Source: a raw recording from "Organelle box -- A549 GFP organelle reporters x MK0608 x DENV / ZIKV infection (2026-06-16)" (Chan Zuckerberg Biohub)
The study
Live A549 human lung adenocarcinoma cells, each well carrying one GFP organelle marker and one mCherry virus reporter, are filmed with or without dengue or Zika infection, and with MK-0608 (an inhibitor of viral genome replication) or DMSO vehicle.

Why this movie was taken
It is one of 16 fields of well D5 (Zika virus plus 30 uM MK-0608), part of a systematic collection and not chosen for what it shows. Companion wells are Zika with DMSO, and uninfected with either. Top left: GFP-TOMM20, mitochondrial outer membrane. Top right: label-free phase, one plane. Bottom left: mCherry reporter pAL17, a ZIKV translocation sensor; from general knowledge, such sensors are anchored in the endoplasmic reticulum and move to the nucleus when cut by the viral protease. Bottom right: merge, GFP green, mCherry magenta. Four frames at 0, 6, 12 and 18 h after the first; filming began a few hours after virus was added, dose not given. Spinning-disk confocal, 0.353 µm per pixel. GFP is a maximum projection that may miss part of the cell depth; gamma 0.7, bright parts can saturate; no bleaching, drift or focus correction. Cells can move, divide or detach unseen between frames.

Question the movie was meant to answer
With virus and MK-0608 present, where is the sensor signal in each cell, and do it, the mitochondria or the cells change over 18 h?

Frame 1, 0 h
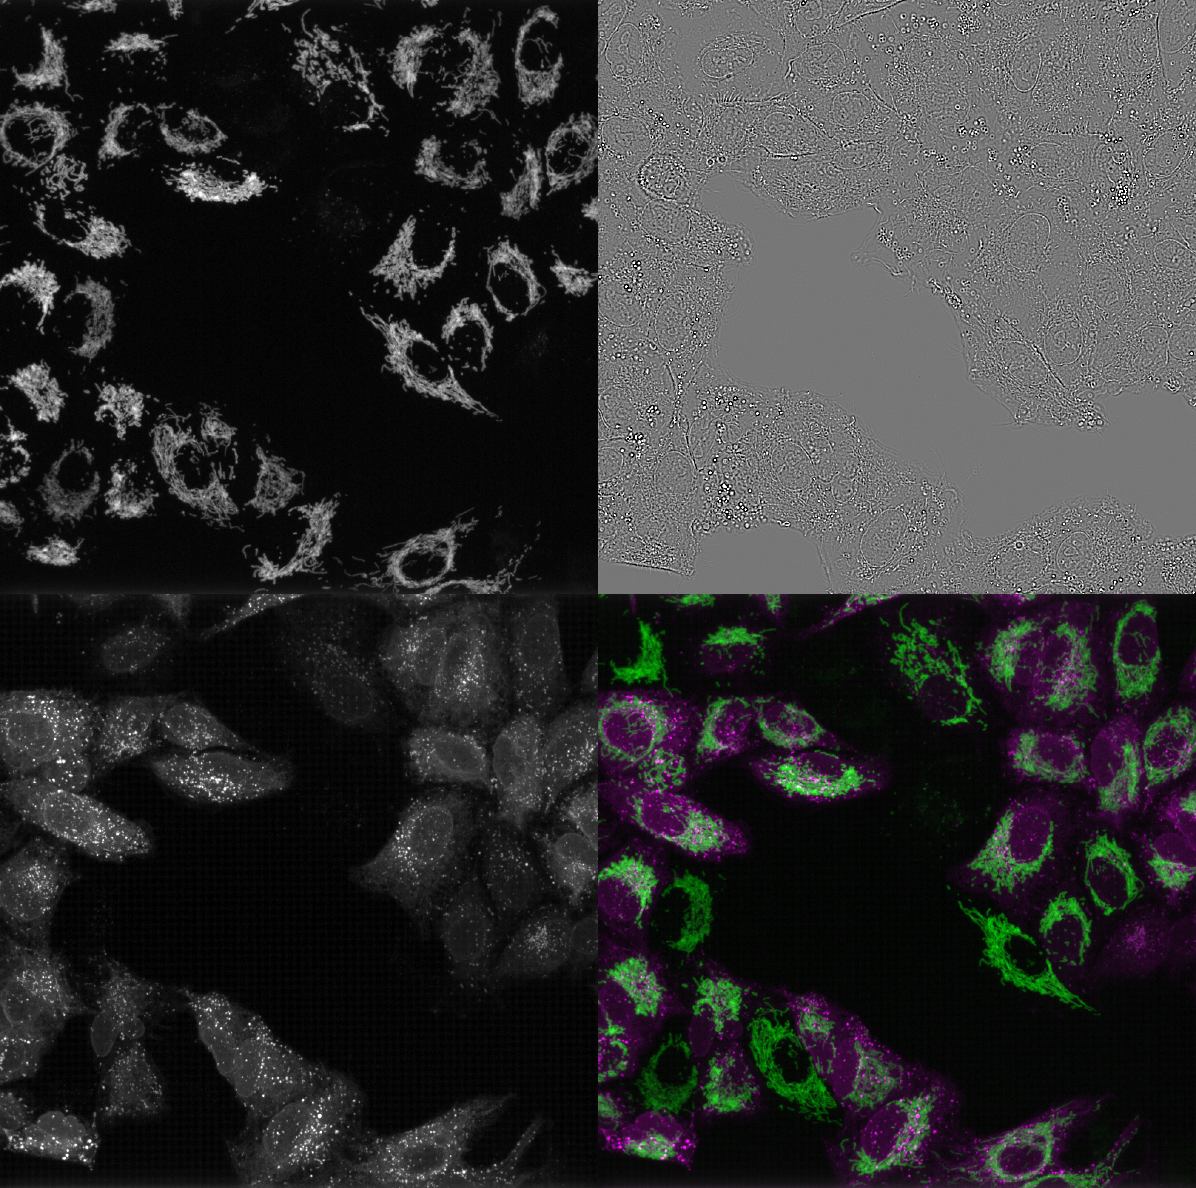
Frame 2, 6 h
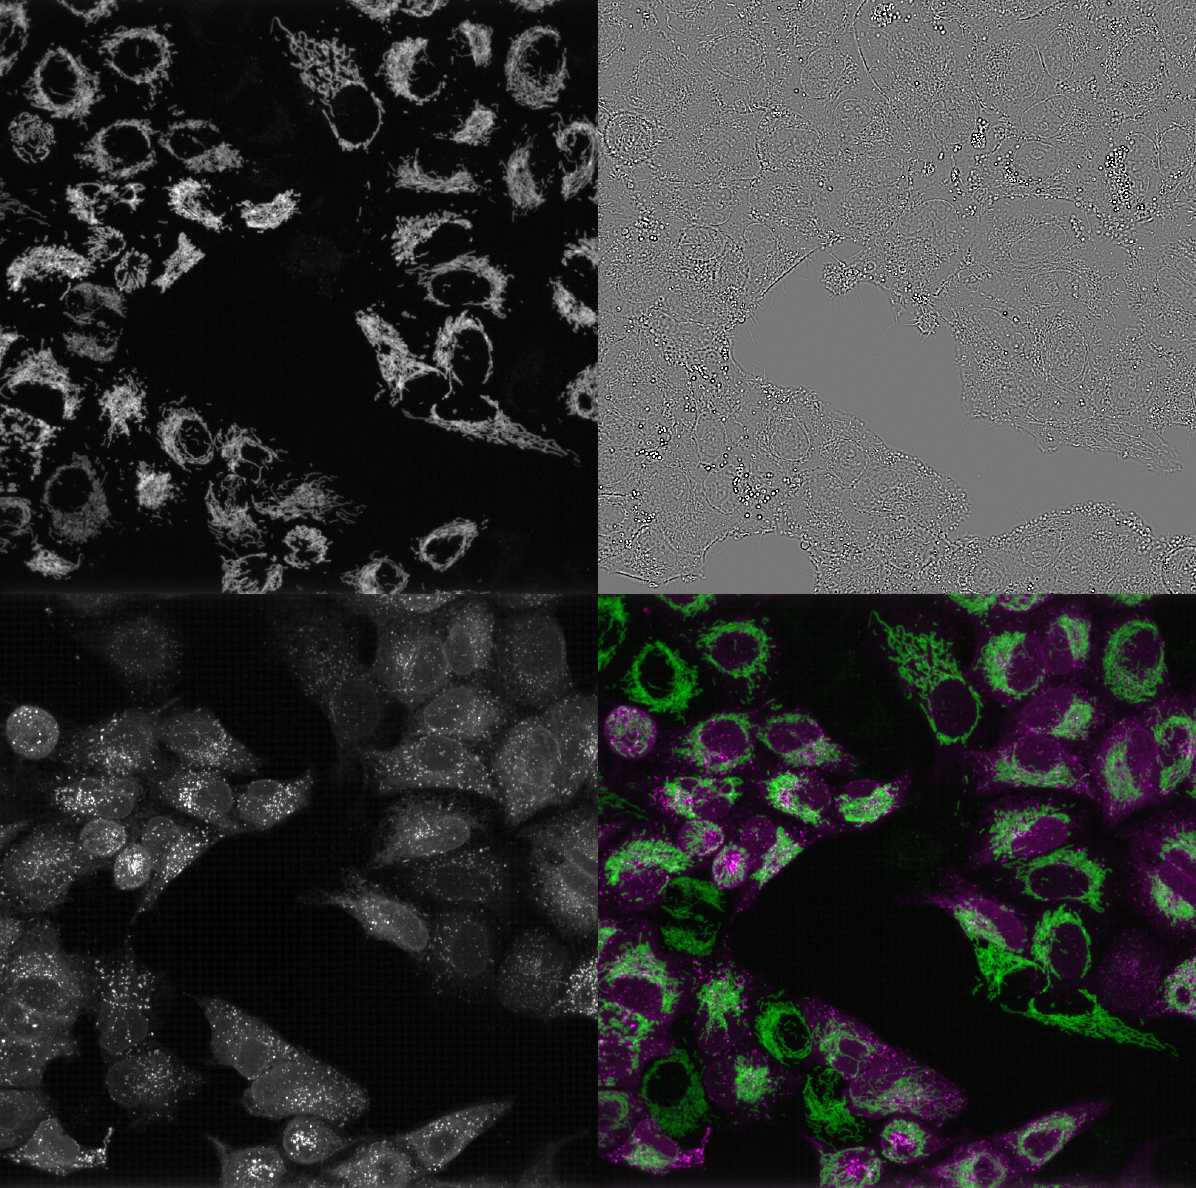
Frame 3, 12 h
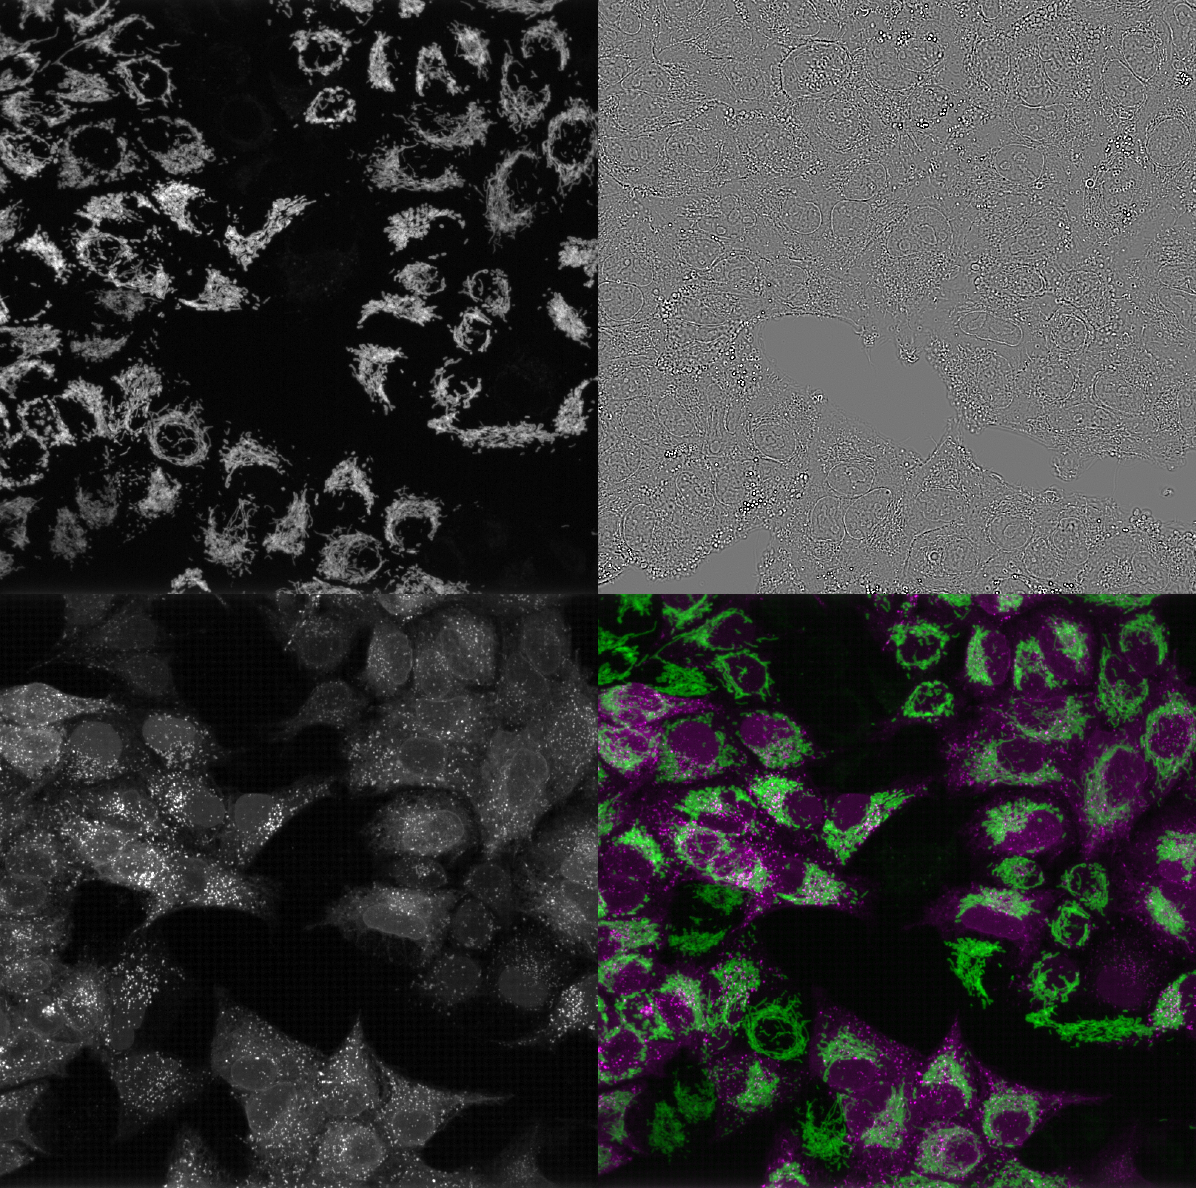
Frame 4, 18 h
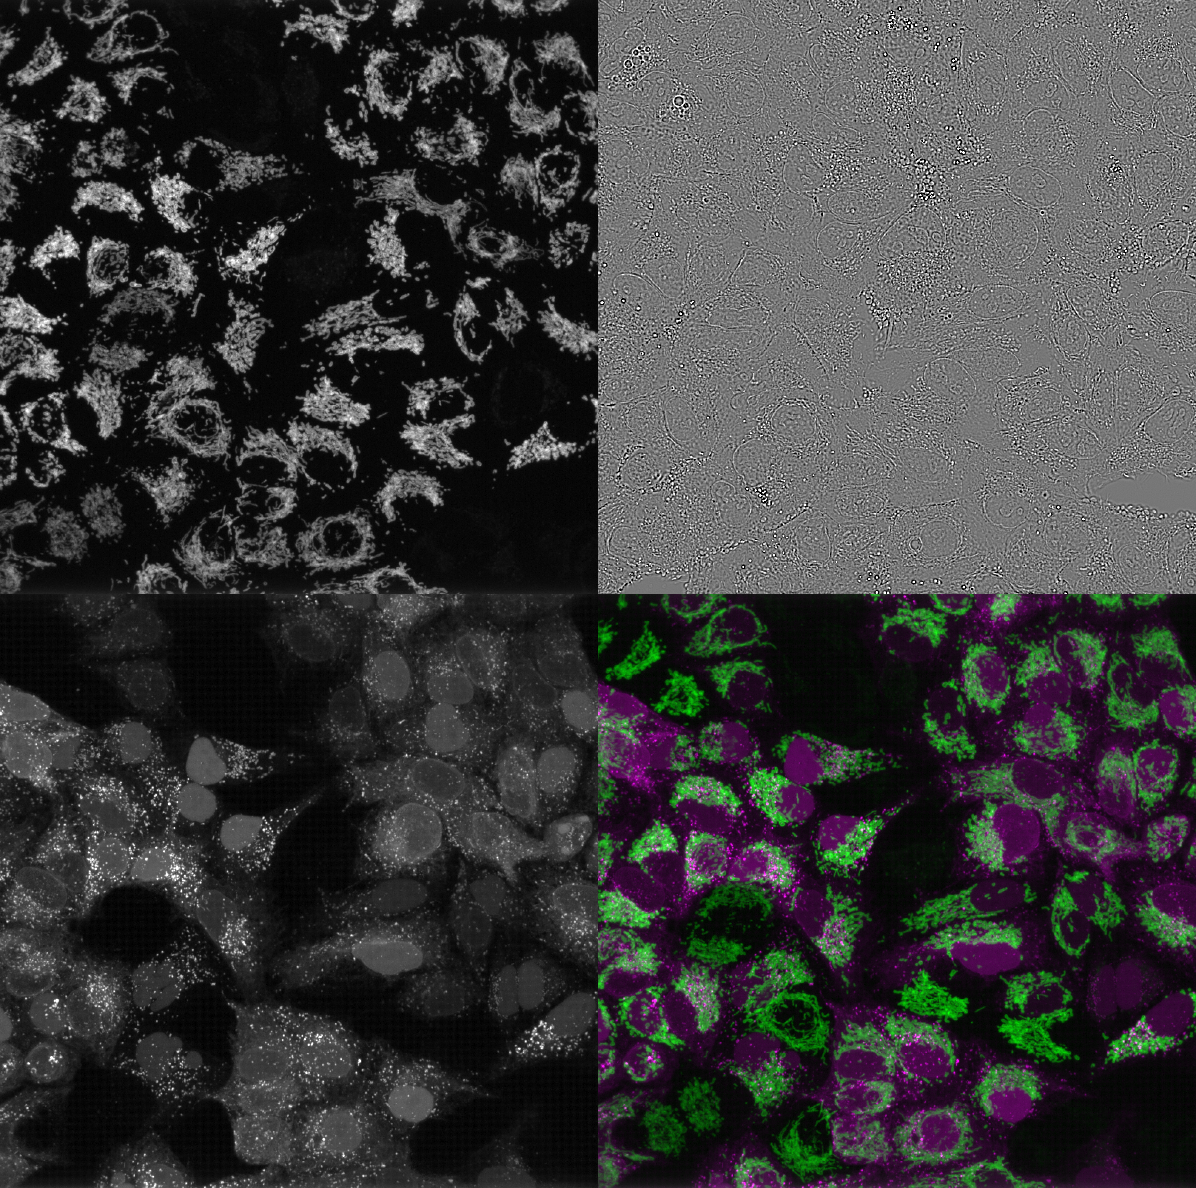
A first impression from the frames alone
Sensor moves into nuclei late and steeply despite 30 uM MK-0608. Nuclei are level at 0 and 6 h. A few fill by 12 h. By 18 h about a quarter of measured nuclei exceed their surroundings by half or more, against about one in twenty before (notes). If protease came only from translating incoming genomes, its supply should be set early and fall as those genomes decay. A late jump fits residual or recovering genome amplification better. A slow build-up of stable cleaved product, loss of drug activity or a second round of infection would also fit. The cause is inference; the timing is seen at six-hour spacing only.

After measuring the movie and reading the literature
Drug-treated Zika cells still trip sensor, later
In Zika-exposed human lung cells kept in a drug that blocks copying of the viral genome, the infection sensor still filled 58 of 122 measured nuclei by 18 hours, later than in one untreated infected field, against 2 of 57 in two uninfected fields.

Not tested here: viral RNA and viral protease were not stained, and there is one well per condition. The cause is therefore inference.

The Zika sensor is a red protein generally held to sit in the ER and enter the nucleus when cut by viral protease. In this drug-treated field nuclei start no brighter than cytoplasm and many are filled at 18 h. Measured against mitochondria-rich cytoplasm, filled nuclei number 0/22, 2/24, 2/33 and 16/44 at 0, 6, 12 and 18 h. Two more fields of the well reach 32/44 and 10/34, so 58/122 overall. Two uninfected fields, one with drug, have 2/57 at 18 h. An automatic detector agrees: 13, 21 and 7 filled in the three drug fields at 18 h, none in the uninfected fields.

Some measurements narrow the claim. Uninfected frames give up to 4/29 false positives, so the few filled nuclei at 12 h in the main field are seen by eye but not above this floor. Maximum projection may contribute to the floor, yet it applies equally to uninfected fields and cannot make their absence. Saturation and bleaching do not explain the rise.

The decisive comparison is the one infected vehicle field opened. It too is flat at 0 and 6 h, then reaches 23/37 at 12 h and 31/40 at 18 h. Lateness is thus the ordinary shape of infection seen by this sensor; a published dengue sensor starts at about 8 h and is half-maximal at about 14 h. What differs in the drug fields is that filling is lower at 12 h in all three (10/91). At 18 h it remains lower in two; D5_9 has caught up (p=0.80).

Delay with variable attenuation is what incomplete inhibition predicts. In Vero cells the drug's EC50 against Zika is 1.3 to 20 uM by assay, and 22 uM lowered viral RNA by 1.7 log10; but 11 uM nearly blocked antigen, which speaks against easy leak at 30 uM. The first reader's premise has support: translation of incoming yellow fever genomes plateaus by 7 h without replication. A steep rise after 12 h fits amplification better, but stable cut sensor could also cross a visible threshold late.

I put residual replication at about 65%, accumulation without copying at 13%, lost or late drug at 12%, a well difference at 7%. The record has no paper and none was found. This is a real, virus-associated, probably ordinary case of partial drug effect. Double-stranded RNA and NS3 staining and a dose series would settle it.

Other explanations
1. Slow build-up of stable cleaved sensor from protease translated off incoming genomes, copying fully blocked: about 13%. For: incoming-genome signal persists; a threshold could be crossed late. Against: 10/91 at 12 h to 58/122 at 18 h is steep. Not testable without RNA or NS3 staining.
2. Loss of drug activity, poor conversion in A549, or late addition letting replication restart: about 12%. Drug timing is not in the record. A subtype of the leading explanation that these data cannot separate.
3. Lower or later infection of well D5 unrelated to drug: about 7%. One well per condition.
4. Second round of infection by released virus: about 2%; needs replication itself.
5. Drug, time, crowding, projection or bleaching artefact: about 1%. Uninfected fields show 2/57 at 18 h.

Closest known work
Nearest, opened: PMC9640912, ER-anchored protease-released NLS reporter in dengue-infected U2OS cells; translocation from ~8 h, half-maximum ~14 h, none in mock. Same sensor principle and late onset; differs in virus and cell, and the passages read show no replication inhibitor.
PMC4862633 (opened): 7DMA against Zika in Vero, dose-dependent partial inhibition, RNA onset 10-12 h, addition can wait to ~10 h. Same drug and virus; population end points.
PMC7157815 (opened): incoming yellow fever genome translation plateaus by 7 h without replication. Bears on the premise; other virus and readout.
PMC5697845 (not opened): dengue protease-released NLS-Cre sensor. PMC12928577 (not opened): nucleoside analogs against dengue.
Left as new: only per-nucleus Zika sensor timing under MK-0608 in A549 cells; not found in searches.

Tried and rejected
Blob counting without a nuclear criterion picked up whole cells and did not separate conditions. Geometric-ring ratios called 15-19% of uninfected nuclei filled and 52% in main frame 4; dropped for gaps and neighbours in the ring. Automatic fractions not used because unfilled nuclei are undersampled. Extra hand counts in uninfected fields raised the known floor to as much as 14% (4/29 at 6 h), which removed the claim of a measured 12 h onset in the main field. Individual cells were not tracked at six-hour steps. Marking was not blinded. Only one DMSO-infected field was opened.

